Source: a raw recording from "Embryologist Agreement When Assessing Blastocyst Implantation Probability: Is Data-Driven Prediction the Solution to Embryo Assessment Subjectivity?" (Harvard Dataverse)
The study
Embryologists and a data-driven model graded time-lapse videos of human IVF embryos for implantation probability. The study concerns agreement and subjectivity in such grading. There are no treatment or control groups.

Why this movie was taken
It is one of the collection of videos made available for grading, not chosen for a particular event, and may be uneventful. It shows one living human embryo in a round culture microwell of a time-lapse incubator (EmbryoScope-type, inferred). Grey is label-free transmitted light at one focal plane, so there are no fluorescent markers and out-of-plane parts are blurred or unseen. The large ring is the wall of the well. There are 469 frames, about 15 min apart (slightly uneven), from 0.4 to 117.6 h on the instrument's clock; clock zero is inferred to be insemination. Frame 100 = 25.1 h, 200 = 50.2 h, 300 = 75.2 h, 400 = 100.3 h. Pixel size, insemination method, culture conditions, grade and outcome are not given. Corner labels are blanked; the compressed video was shrunk to 360 px with fixed contrast and no registration. Abrupt whole-field changes of position, focus or brightness are probably from the instrument or dish handling.

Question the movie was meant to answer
How does this embryo change over the recording, and when, as a basis for grading it?

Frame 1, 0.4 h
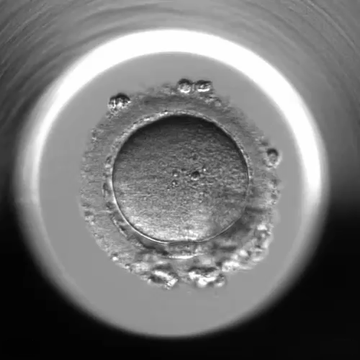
This is a single human egg at the start of development, enclosed by the zona pellucida, a thick glycoprotein coat whose rough outer face still carries a few rounded cells and clumps, probably remnants of the maternal cumulus-corona. The egg arrests in metaphase of meiosis II until a sperm triggers calcium oscillations. It then normally completes meiosis, extrudes a second polar body, and builds one pronucleus around each parental genome. Cleavage follows without growth, run at first on maternal RNA and protein, with the main activation of the embryo's genome around the four- to eight-cell stage. Compaction and a fluid-filled blastocyst should come by about day five. The recording asks whether and when this embryo passes each step, since timing and regularity inform its grade.

At 0.4 h the egg is one undivided cell with a smooth, round membrane, nearly filling the zona. A flattened body in the narrow perivitelline space, slightly indenting the egg, is probably the first polar body, which would mark the egg as mature. No pronuclei are visible, as expected this early, so fertilization cannot yet be judged. The few small round inclusions near the centre of the finely granular cytoplasm are more likely vacuoles or lipid-like bodies than nuclei.

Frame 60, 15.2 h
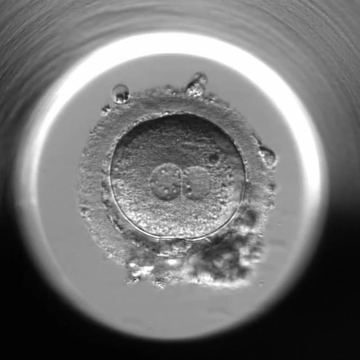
The egg has been fertilized and is now a zygote with two pronuclei, the normal count, since each parental genome has built its own nuclear envelope. Completion of meiosis probably shows first: between about 2.2 and 3.9 h a new body appears in the perivitelline pocket against the egg and comes to lie beside the presumed first polar body, so it is probably the second. In other zygotes extrusion falls near 3.6 to 4 h (PMC11989818).

A pronuclear outline is faint at 5.4 h and both pronuclei are visible by 6.4 h, still apart at 7.9 h. They enlarge and meet by about 10.4 h, then swing side by side near the cell centre, with a flattened contact by 15.2 h. Growth probably reflects nuclear import and chromatin decondensation, with DNA replication likely under way. In other zygotes, microtubules and dynein draw pronuclei together for a shared first division.

The small spots inside are nucleolar precursor bodies; in the smaller pronucleus several now gather near the contact. That pronucleus arose nearer the polar bodies, so it is probably maternal. The original inclusions stayed outside both pronuclei and shifted toward the cortex, supporting their non-nuclear identity. No cleavage has begun.

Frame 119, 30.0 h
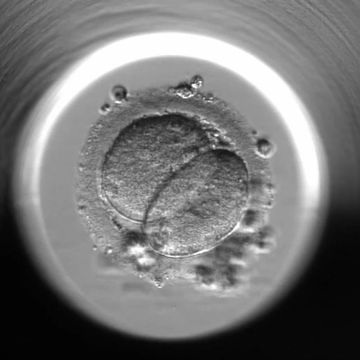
The zygote has completed its first mitosis and is now a two-cell embryo. Its pronuclei are still side by side at 18.9 h, though their nucleolar bodies have just faded, and both are gone by 19.2 h, leaving evenly granular cytoplasm, so the envelopes broke down as the cell entered mitosis. In human zygotes the two genomes then gather on a spindle before an actomyosin ring cuts the cell. That machinery is invisible here, but its furrow is: the membrane is still smooth at 21.2 h, notched at 21.4 h, and two cells are distinct by 21.7 h. This is fairly early for human embryos, if clock zero is insemination.

The two blastomeres look broadly similar in size, though their overlap prevents a firm comparison. They swing and settle against each other by about 24.4 h, then change little, consistent with a long second cell cycle spent copying DNA. A pale round area in one cell, visible from about 25 to 29.5 h, is probably its nucleus. It is gone by 30.0 h while the surrounding granules stay sharp, so envelope breakdown at mitotic entry is likelier than a focus change. Small bodies in the cleft are probably minor cytoplasmic fragments.

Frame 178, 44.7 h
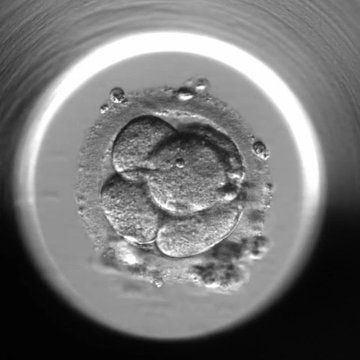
The embryo has completed its second round of cleavage and begun its third. One blastomere splits at about 31.7 h while its sister remains whole, and the sister divides between 33.2 and 33.7 h, giving a three-cell stage of about two hours. The embryo is then probably four-celled, with one cell partly hidden. The 10 to 12 h between rounds leaves time for DNA replication and argues against abnormally rapid cleavage.

The four cells regroup by about 35 h, then hold nearly still through 42.2 h, roughly tetrahedral, in a long interphase. A pale centre in the nearest cell is probably its nucleus. In other human embryos, maternal products still dominate here as transcription from the embryo's own genome rises.

At 43.7 h the large flank cell elongates and pinches, and by 43.9 h it is two cells, so at least five are present at 44.7 h. Staggered divisions are normal, and mixed cell sizes are expected midway through a round. Fragments remain few, gathered in one cleft. The cells keep distinct, rounded borders, so compaction has not begun.

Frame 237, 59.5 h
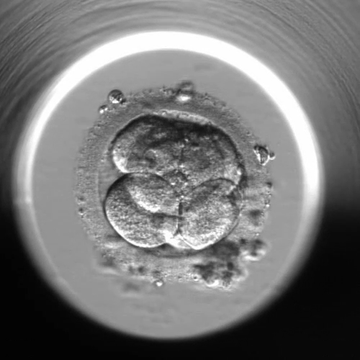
The embryo has probably completed its third round of cleavage, reaching about eight cells, and has since paused between divisions. The large nearest cell divides at about 45.9 h, and the lowest cell divides at about 48.4 h, after which the cluster rearranges and settles by about 50 h. The hidden cell's division is not seen and overlap prevents an exact count, but this timing would be normal to fairly early for a human eight-cell stage.

From 52.0 to 57.0 h the cells mostly hold their places, consistent with a long interphase. In other human embryos, the major wave of embryonic transcription occurs around this stage, as maternal RNAs are cleared.

The pause then ends. From about 58 h the upper cells shift and change shape, and by 59.5 h the notch between them has flattened into an almost continuous contour, while the lower cells meet along a straighter border. Because the flattening accompanies visible cell movement, repositioning explains it better than compaction, though some widening of contacts cannot be excluded. The lower cells still bulge separately. Small bodies at the central junction may be fragments, and remain few.

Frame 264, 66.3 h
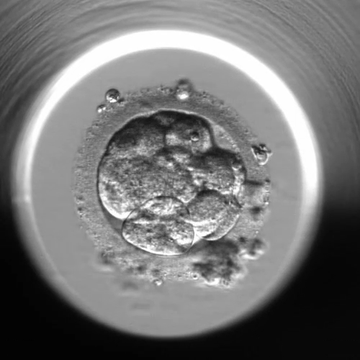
The embryo has probably entered its fourth round of cleavage, moving beyond eight cells, and it is not yet compacting. From 60.5 to 65.0 h the cells change outline and place almost hourly, while debris on the zona stays put, so the cluster itself is moving within its coat. Some shifts may be whole-cluster rolling; others probably reflect cells rounding for mitosis and daughters resettling. Overlap prevents tracing each division.

The cluster rearranges abruptly between 66.1 and 66.3 h. Small cells with distinct borders now lie beside a much larger mass, consistent with some blastomeres having divided before their neighbours, although that mass could be two overlapping cells. A dense, round body, carried by one upper cell since about 64 h, may be a vacuole or a fragment on its surface.

A deep cleft separates the upper cells by 63.0–64.0 h, showing that their contacts are not stable. In other embryos, mitotic rounding loosens contacts temporarily, and stable compaction usually follows this round.

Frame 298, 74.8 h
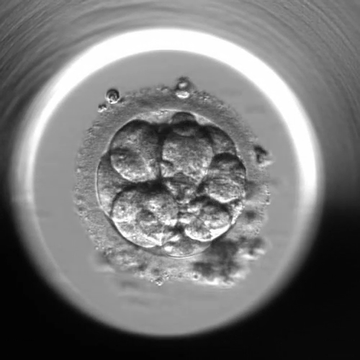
The embryo is working through its fourth round of cleavage unevenly, and now probably has ten or more cells. Cells reshuffle almost every frame between 66.6 and 67.3 h, and small bodies, probably fragments, appear along one flank. Several small blastomeres crowd that flank by 72.0 h, while one much larger, smooth-outlined cell remains intact from 70.5 to 74.1 h. This favours a real lagging blastomere over the two overlapping cells I allowed for at 66.3 h, although the reshuffling at 69.0 h breaks the tracing.

The laggard then probably divides. A border crosses it at 74.3 h, smaller rounded cells occupy its place at 74.6 h, and by 74.8 h two of them flank a deep cleft. A neighbour moving in is less likely over so short a time.

Such asynchrony is common as cell cycles diverge and the embryo relies more on its own transcripts. The cluster keeps shifting within the zona, probably from mitotic rounding and daughters resettling. The fragments are more noticeable than before but still a minor share. The blastomeres still bulge separately, so stable compaction has not begun, which is not late for day three.

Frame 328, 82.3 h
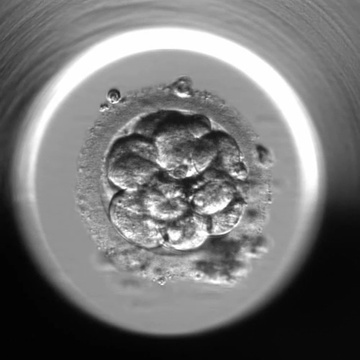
The embryo is probably finishing its fourth round of cleavage and settling into a longer interphase, with about a dozen or more cells. The cluster reshuffles between 74.8 and 76.0 h, then most outer cells keep their places through 81.0 h, unlike the earlier near-hourly movement. One broad cell beside the former cleft remains the largest. By 77.3 h it is about four-fifths as wide as the laggard was, or roughly half its volume if both are round, so it fits a daughter of that cell. A border crosses its area by 79.8–81.0 h, suggesting a further division, though an overlapping neighbour could produce it.

By 82.3 h the blastomeres form a ring around a rounded central cell, and narrow gaps of perivitelline space lie between the bulging cells and the zona. The cluster may be drawing inward as cortical tension and E-cadherin contacts strengthen, as in other embryos before compaction, but repositioning could also explain it. Deep grooves and distinct borders persist, so compaction is not established. Small bodies, probably fragments, remain between cells and at the edge.

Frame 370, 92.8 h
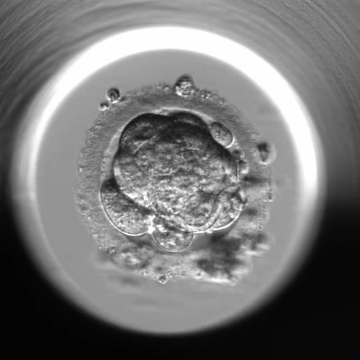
The embryo has compacted into a morula, but only partly, because several cells remain outside the joined mass. Blastomeres still bulge separately at 84.0 h. Borders start to soften at 85.8 h, and the central cells lose much of their outline by 87.5 h. By 89.3 h most form one broad mass with a smoother contour, which it keeps through 92.8 h. Some internal borders show again around 91 h, but the outline does not break up, so the mass has not clearly loosened.

In other human embryos, rising actomyosin tension at the cell-medium surface drives compaction, while E-cadherin holds the contacts. This prepares outer cells to polarize and seal junctions before a cavity forms.

Two rounded cells on one flank stand apart from about 89 h and were never seen to join. One flattens against the mass by 92 h, and a smaller round cell protrudes there by 92.8 h, while the other still bulges. A third cell is pressed along the edge, and a smaller body, either a cell or a fragment, sits opposite. Cells left out from the start count as excluded in other time-lapse studies, where partial compaction goes with lower blastocyst formation and grade (PMC9883889). These may have weak tension or adhesion, or may yet join. The timing is ordinary for day four; incomplete inclusion could lower the grade.

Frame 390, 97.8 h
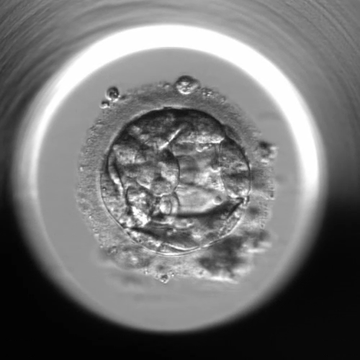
The embryo has begun cavitating and is now an early blastocyst. Cell borders sharpen again within the compacted mass by about 94.3 h. Clear spaces open between cells from about 95.3 to 95.8 h, and by 97.8 h they form a larger cavity on one side, still crossed by cell borders. In mammalian embryos, outer cells becoming trophectoderm seal tight junctions and pump sodium inward with Na⁺/K⁺-ATPase; water follows, partly through aquaporins. Fluid pressure probably explains why the embryo now fills the zona, erasing nearly all the perivitelline space. The zona has not clearly thinned.

The bulging flank cells begin to flatten at about 93.3 h, before any cavity is visible, and are thin crescents by 94.3 h; they lie within the smooth outer contour by 97.8 h. Because they spread before fluid could press them, active adhesion to the mass is likely, and they may have joined the epithelium. The small opposite body also flattens and is lost from view. My concern about incomplete inclusion is weaker but unresolved. Rounded cells beside the cavity could be the future inner cell mass, though identity is not yet clear. Cavitation near 96 h is timely.

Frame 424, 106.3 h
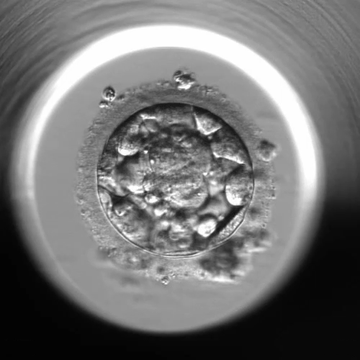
The early blastocyst enlarges its cavity, loses fluid more than once, then refills, while its inner cells gather into a compact mass. By 99.3 h the spaces have mostly merged into one blastocoel, with the cell cluster on one side. Small contractions at about 99.6 and 101.1 h then thicken the wall cells and shrink the cavity. The cluster rounds into it by 102.1–103.6 h and is probably the inner cell mass, strengthening my earlier suggestion, though no marker confirms its fate.

The largest contraction falls between 104.1 and 104.3 h: the cavity narrows sharply, outer cells bulge inward and slivers of perivitelline space reopen, so the embryo has probably lost fluid. In other blastocysts, leaking junctions, sometimes around dividing cells, or trophectoderm contraction can cause this.

The embryo presses against the zona again by about 105.3–105.6 h, and by 106.3 h is slightly wider than at 97.8 h, so pumping and sealing resumed within about an hour. The mass now looks central with clear spaces around it; because most wall cells kept their places, it was probably drawn in by the collapse rather than turned by rolling. Outer cells are still thick and few. One round body separates from the wall after the collapse, and it and smaller ones beside the mass may be excluded cells or fragments.

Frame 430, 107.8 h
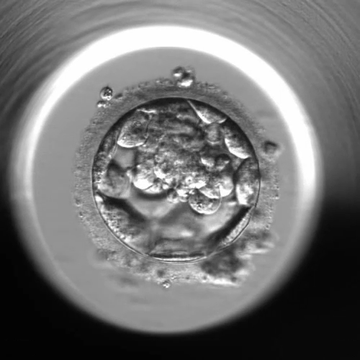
The blastocyst is expanding quickly as its outer epithelium holds and pumps fluid, and its inner mass separates from the wall on one side. The embryo widens by about 7% in 1.5 h, roughly a fifth more volume if it is nearly spherical, and the zona around it begins to thin, probably stretched by cavity pressure.

The scattered spaces merge into one broad blastocoel. At 106.6 h a cell seems to span from the mass to the opposite wall; by 106.8 h it looks rounded, and it then moves toward the mass with its smaller neighbour. Adhesion to the mass probably outlasts adhesion to the wall as fluid separates them. A sharper shift by 107.8 h leaves the mass to one side, with rounded cells along its edge.

The outer cells largely keep their places, so the mass moved within the shell. The mass is lumpy rather than tightly packed, and some wall cells remain thick while those opposite it flatten.

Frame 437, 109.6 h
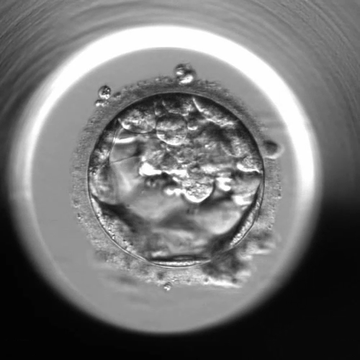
The blastocyst keeps inflating, and its wall is beginning to stretch into a thinner epithelium. It widens by about 5–6% in 1.8 h, or roughly 18% in volume if nearly spherical. Growth halts for one frame at 109.1 h, with a barely measurable retraction, then resumes at its former rate with no collapse, so trophectoderm junctions are holding while ions and water continue to enter. Several wall cells that bulged inward flatten, most clearly beside the mass, as expected when cavity pressure stretches them. The attached zona debris moves outward, showing that the zona is being pushed out too.

The presumed inner cell mass loses many of its rounded outlines by 108.3–109.1 h. The knob-like cell at its cavity edge becomes a blunt, broader-based projection, which suggests stronger adhesion, although defocus could blur borders. From 108.3 h a fine line joins the mass's flank to the wall; it is probably a cytoplasmic strand drawn out as they separate, or a thin cell border.

A rounded cell becomes distinct near the mass at 109.6 h, perhaps entering mitosis or simply moving into focus. Small excluded bodies remain in the blastocoel.

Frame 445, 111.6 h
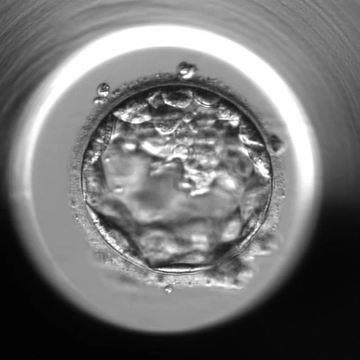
The blastocyst keeps inflating without collapse, showing that its trophectoderm stays sealed while it pumps fluid. It widens by about 8% in 2 h, or roughly a quarter more volume if nearly spherical, slightly faster than before. The zona stretches thinner, and wall cells beside the mass flatten into angular, tapering shapes, as expected of an epithelium under pressure.

The presumed inner cell mass loses its projecting knob between 109.8 and 110.3 h, leaving a ragged cavity edge with small bodies, possibly blebs or fragments. The cell may have been drawn in or moved out of focus. Fine strands still link mass and wall at 110.8 h, one carrying bead-like swellings, but are gone by 111.3 h. They probably snapped or retracted as the gap widened, favouring cytoplasmic strands over a cell border.

The rounded cell near the mass persists to 111.3 h, then looks smaller and less distinct, with no visible division. This weakens my suggestion that it was entering mitosis. The mass itself remains loose, its limits blurred by focus.

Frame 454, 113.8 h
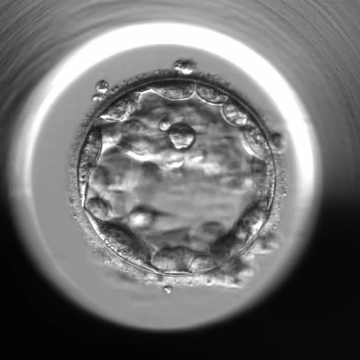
The blastocyst's expansion is interrupted by a brief contraction, from which it recovers. It grows steadily until 112.6 h, then narrows by about 1.6% within 15 min, roughly 5% of its volume if nearly spherical, and regains its lost width by 113.8 h. Net widening is therefore only about 4% in 2.2 h. The step is much smaller than at 104.3 h and opens no perivitelline gap, but it implies a short leak or a pull by the trophectoderm, after which sealing and pumping continue.

Wall cells become plumper as this happens. They bulge into the blastocoel as separate domes, and at 112.8 h two cells fill a stretch of wall that was thin at 112.6 h, as expected if stretch is suddenly released; division or cells shifting into focus could contribute.

The presumed inner cell mass loses its sharp, ragged edge by 112.1 h, probably because it moved out of focus. A round, granular cell lies clear on its cavity side at 111.8 h. It matches the width of the rounded cell seen earlier near the mass, and may be that cell coming loose. By 112.3 h it is about a fifth narrower, then carries small protrusions without visibly dividing, so it may be an excluded or dying cell.

A rounded cell near the opposite side at 112.3 h is followed by two rounded bodies at 113.6 h, possibly daughters, but the tracing is uncertain.

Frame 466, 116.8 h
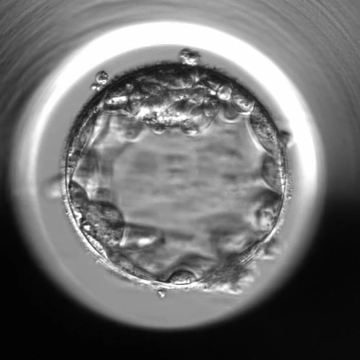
The blastocyst resumes the steady expansion it had before the contraction, widening by about 11–13% in 3 h, or roughly 40% more volume if nearly spherical. No further contraction interrupts it. The trophectoderm is sealed and pumping, and the zona, now a thin rim, keeps yielding.

The presumed inner cell mass becomes clear against one wall by 114.6 h, rounds into a compact dome by 115.8–116.3 h, then looks broader and lumpier by 116.8 h. Rolling or a focus change may have revealed it, but tighter adhesion could explain the rounding. Strand-like bridges join its flank to the wall between 114.3 and 116.3 h, probably cytoplasmic links left as fluid parts them. The granular cell merges into the mass's texture after 114.3 h, without visible division.

Most wall cells flatten, but one dark, granular cell that had lain along the wall rounds up and bulges inward by 116.3 h, so the epithelium remains uneven. A blurred body appears against the outside of the zona at 116.8 h, absent 15 min before. It could be debris or the first trophectoderm pushed through an opening; hatching is not established.

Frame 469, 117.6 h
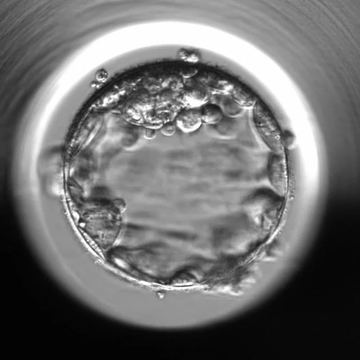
The blastocyst is still inflating, by about 2% in width over 0.8 h, so the trophectoderm remains sealed at the end of the recording. It may also be starting to hatch. The blurred body outside the zona enlarges over each of the last frames, stays pressed against the coat and has two lobes by 117.6 h. Drifting debris would not be expected to grow in place, so this favours trophectoderm pushing through an opening outside the focal plane, although the visible zona remains continuous and no breach is seen.

The presumed inner cell mass regains a sharper, rounded edge, but it still carries loose cells. A large round cell becomes distinct on its cavity side at 117.3 h, and two unequal round cells lie there at 117.6 h. Poorly integrated or dying cells are likelier than daughters, as no division is traced. The granular wall cell grows a small bud, probably a bleb.

The embryo therefore ends as an expanded day-five blastocyst, reached on ordinary timing, with an uneven wall and a less cohesive inner mass.

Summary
A human embryo first divides without growing, then seals an outer epithelium and pumps fluid to form a blastocyst. This egg probably released its second polar body between 2.2 and 3.9 h and formed two pronuclei, visible by 6.4 h and in contact by about 10.4 h; they vanished between 18.9 and 19.2 h as mitosis began. It had two cells at 21.7 h, three at 31.7 h, probably four at 33.7 h, five at 43.9 h and probably about eight by 50 h. A staggered fourth round followed, with one large laggard dividing near 74.5 h. Compaction began near 85.8 h and left flank cells outside the joined mass from about 89 h. Fluid spaces opened near 95.5 h, presumably by trophectoderm ion pumping with water following. The blastocyst contracted slightly at 99.6 and 101.1 h, more strongly at 104.3 h, and once more, by about 1.6% in width, at 112.8 h, resealing each time. From 109.6 to 117.6 h it widened by nearly 30%, about doubling its volume or slightly more if nearly spherical, while the zona thinned to a rim. A presumed inner cell mass ended against one wall.

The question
The movie answers this partly. It clearly shows normal two-pronuclear fertilization (6.4–18.9 h), first cleavage (21.4–21.7 h), incomplete compaction (85.8–92.8 h), cavitation (95.3–97.8 h) and full expansion (106.3–117.6 h), all at ordinary or fairly early times if clock zero is insemination. Favourable features are few early fragments, evenly spaced early divisions and strong expansion. Features that could lower a grade are cells left out at compaction, repeated contractions, a loosely edged inner mass and an uneven trophectoderm with some thick cells. In other studies partial compaction and spontaneous collapse go with poorer outcomes (PMC9883889, PMC10546075), but most contractions here were small. Overlap and one focal plane prevent exact cell counts after about 44.7 h and a firm grade of either lineage. Implantation and chromosome status cannot be judged.

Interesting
Cells bulged outside the compacted mass at 92.8 h, a round granular cell shrank beside the inner mass at 111.8–112.3 h, and loose round cells lined that mass at 117.6 h. The embryo may be excluding weakly adhesive, aneuploid or dying cells, but these were not traced to each other, and the flank cells spread over the mass from 93.3 h and may have joined it. I am sure of the cells, unsure of the link. Three-dimensional lineage tracking, caspase staining and single-cell sequencing in research-donated embryos would test it.

Fine strands joined inner mass and wall from 108.3 to 110.8 h and again at 114.3–116.3 h. They could be passive tethers or signalling projections, since vesicle-like bodies move along such strings in other human blastocysts (PMC10366360); I moderately favour tethers. Live membrane and actin labels, with laser cutting, could distinguish these by showing tension and any effect on the mass.

A two-lobed body outside the zona grew from 116.8 to 117.6 h, possibly trophectoderm hatching through a small opening, natural or made by laser. Confidence is low to moderate. Existing focal planes, laboratory records and longer imaging would settle it.

